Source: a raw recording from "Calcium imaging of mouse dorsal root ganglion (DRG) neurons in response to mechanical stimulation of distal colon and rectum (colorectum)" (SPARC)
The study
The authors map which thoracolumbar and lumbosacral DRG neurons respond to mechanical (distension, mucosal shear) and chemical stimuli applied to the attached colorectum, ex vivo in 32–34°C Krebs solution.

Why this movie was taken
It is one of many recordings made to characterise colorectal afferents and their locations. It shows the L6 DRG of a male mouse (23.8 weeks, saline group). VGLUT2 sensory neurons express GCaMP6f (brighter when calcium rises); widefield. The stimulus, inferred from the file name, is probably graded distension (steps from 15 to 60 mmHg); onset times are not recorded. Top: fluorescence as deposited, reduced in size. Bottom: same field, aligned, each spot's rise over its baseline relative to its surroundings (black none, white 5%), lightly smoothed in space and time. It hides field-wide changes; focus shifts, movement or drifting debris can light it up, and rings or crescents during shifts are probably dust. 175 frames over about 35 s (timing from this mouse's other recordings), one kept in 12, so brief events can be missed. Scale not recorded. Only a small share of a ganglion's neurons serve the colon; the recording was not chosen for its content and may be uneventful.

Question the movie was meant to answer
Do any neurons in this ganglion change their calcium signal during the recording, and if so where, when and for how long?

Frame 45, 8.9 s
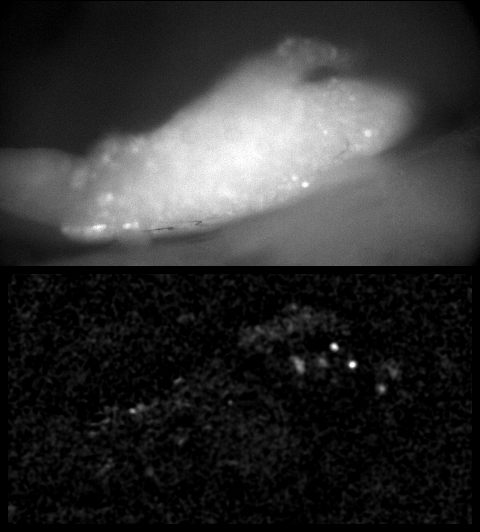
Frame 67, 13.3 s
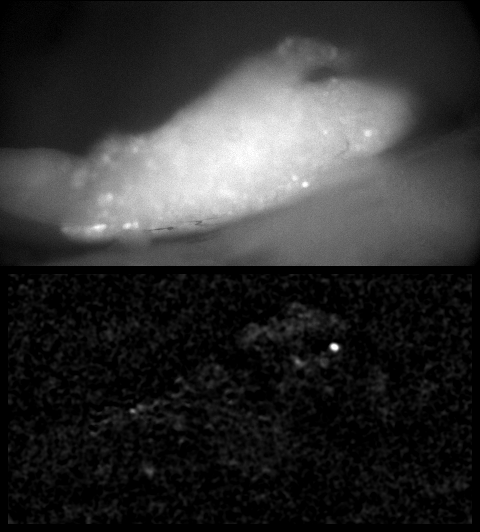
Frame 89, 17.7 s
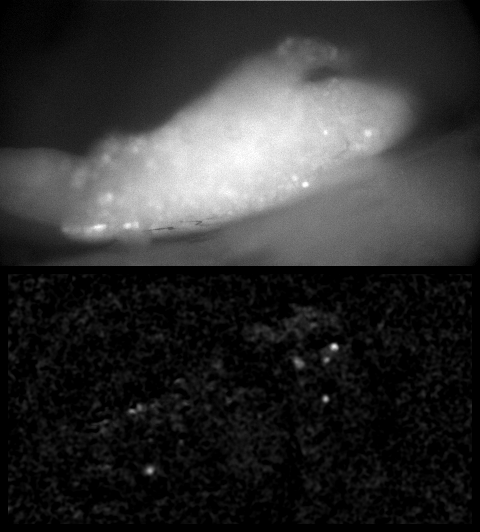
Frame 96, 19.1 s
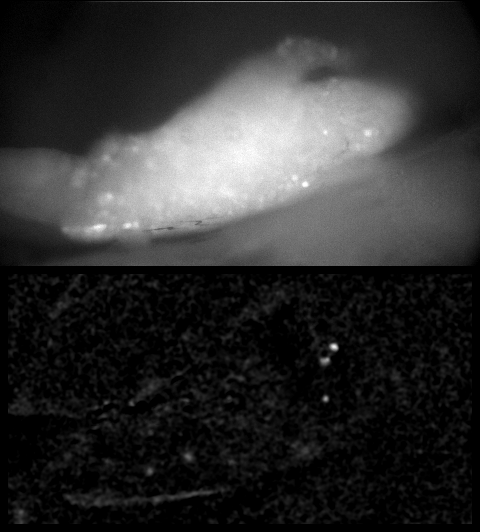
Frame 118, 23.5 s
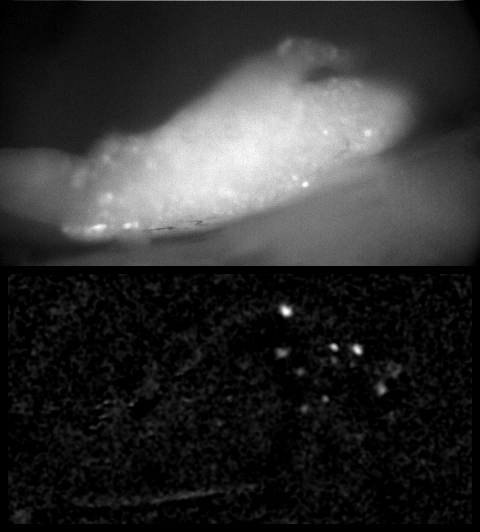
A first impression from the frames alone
Four shared firing spells at near-regular spacing, with a fifth expected slot left empty. Seen: groups of compact somata rise near 6.1, 12.5, 18.7 and 25.3 s and mostly fall near 10.3-11, 17.3, 23.6 and 30.2 s. Tiny tissue shifts mark these times. Onsets are about 6.2-6.5 s apart, and no group rise follows near 31.6 s. Inference: four externally timed distension steps fit better than intrinsic rhythm, because starts and stops are both locked and the series ends. The alternative is that ganglion or nerve movement excites axons or distorts local signal.

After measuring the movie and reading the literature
Gut nerve cells follow four timed pressure steps
Thirteen spots in one ganglion brighten in one or more of four roughly five-second periods (only one spot in all four), which fits the laboratory's published four-step gut-inflation protocol better than a rhythm of the cells' own, although no pressure log is available to prove it.

Colorectal afferents report stretch of the gut wall, and here the stretch is applied by valves opened from the imaging program. The question is whether four spells of brightening, with a fifth slot empty, reflect that program or the ganglion itself. The decisive test, a pressure log, is not available, and movement without distension cannot be tried.

What is seen: four on/off periods starting near 6.0, 12.5, 18.7 and 25.3 s. Of 15 bright sites measured, 13 follow at least one period and two drift slowly. Counts per period are 6, 1, 7 and 12 of 13, and one cell follows all four. So "shared spells" is too broad: the second belongs to one cell. Nothing new rises at 31.6 s.

Movement is the main artefact. Tissue shifts accompany the periods, and movement with drift fits 12-49% of the variance at these sites; removing it weakens the pattern in three of the four L6 distension runs. Because stimulus and movement share timing, that does not decide. Random tissue spots do: at most 2 of 400 pass the same rule in any period, and step maps show bright blobs without dark partners. The traces come from the unprocessed panel, so display smoothing did not make them.

Other runs support an external clock within this ganglion. The pattern is at least partly present in three of three other distension runs (p=0.0065, 0.0145, 0.023; one survives correction for five movies) and absent in the one shear run (p=0.76). Against a rigid clock, Lyr0_2 runs about 1.2 s late and Lyr1_3 starts early. Against a simple rising staircase, step 4 recruits fewest sites in both of those. An L1 ganglion from another mouse does not repeat it, with only two sites.

The source then explains the number and length: 15, 30, 45 and 60 mmHg in 5-s steps, valve-controlled, with movement during stimulation. Captions suggest that such responses are plotted. Guo et al. 2019 used the same steps. The empty fifth slot is, by inference, the end of the protocol.

I therefore put distension steps at about 90%. Cause and pressure order are inferred. The leftover, three of 13 sites answering only the first and last steps, is seen at 1 of 67 sites in the other three L6 distension runs and is not a stable finding.

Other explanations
1. Movement or focus artefact making the rises: about 4% as the main cause. For: movement, squared movement and linear drift together fit 12-49% of variance in the main sites; with mean brightness added, a median of 46-69% in the automatically chosen sites of each movie, up to 91%; regression also lowers the step score (0.83 to 0.58 main, 0.97 to 0.38 Lyr1_3, 0.85 to 0.42 Lyr0_2). Movement and stimulus share timing, so this regression cannot separate them. Against: almost no control spots pass, no negative blobs, different sites at different steps with late onsets.
2. Traction on nerve or ganglion exciting axons: about 4%, not separable here. Against: step 2 moves the tissue but recruits 1 of 13.
3. Intrinsic rhythm or spontaneous colon contraction: about 2%. Against: near-fixed times in separate runs, absent with shear.
4. Processing: bottom-panel baseline and smoothing cannot have made it, as the traces come from the top panel. Keeping one frame in 12 (about 5 per s) can hide brief events but is ample for 5-s plateaus. No duplicate frames in five movies.

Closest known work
PMC7991386 (opened): same laboratory, VGLUT2/GCaMP6f ex vivo preparation, four 5-s pressure steps and evoked neuronal signals; nothing in the four-step pattern is left as new. PMC6513768, Guo et al. 2019 (opened, passages): same pressures and 5-s steps, Figure 3B caption on graded distension, 90.8% of 791 lumbosacral colorectal afferents in L6; differs in microscope (10x, 100 frames/s, 27 s) and animals. What is left is only the unstable step preference of 3 sites, not described in the passages read.

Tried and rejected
Phase correlation failed; least-squares registration replaced it but flips between states. A fixed frame-difference threshold found no peaks in the main movie although smaller peaks are visible, so it is not used as a negative. The zero-lag template test failed for Lyr0_2 (fraction 0.39); the free-lag test gave p=0.023, a test chosen after seeing the delay. The main movie's own p=0.0015 is circular because the template came from it. In the automatic site list of the main movie 13 of 25 sites follow no step and none follows all four; that list includes edges and excludes some margin sites. Noise SD comes from the traces themselves. Single-cell matching between movies allows 3 px and may mix focal planes.

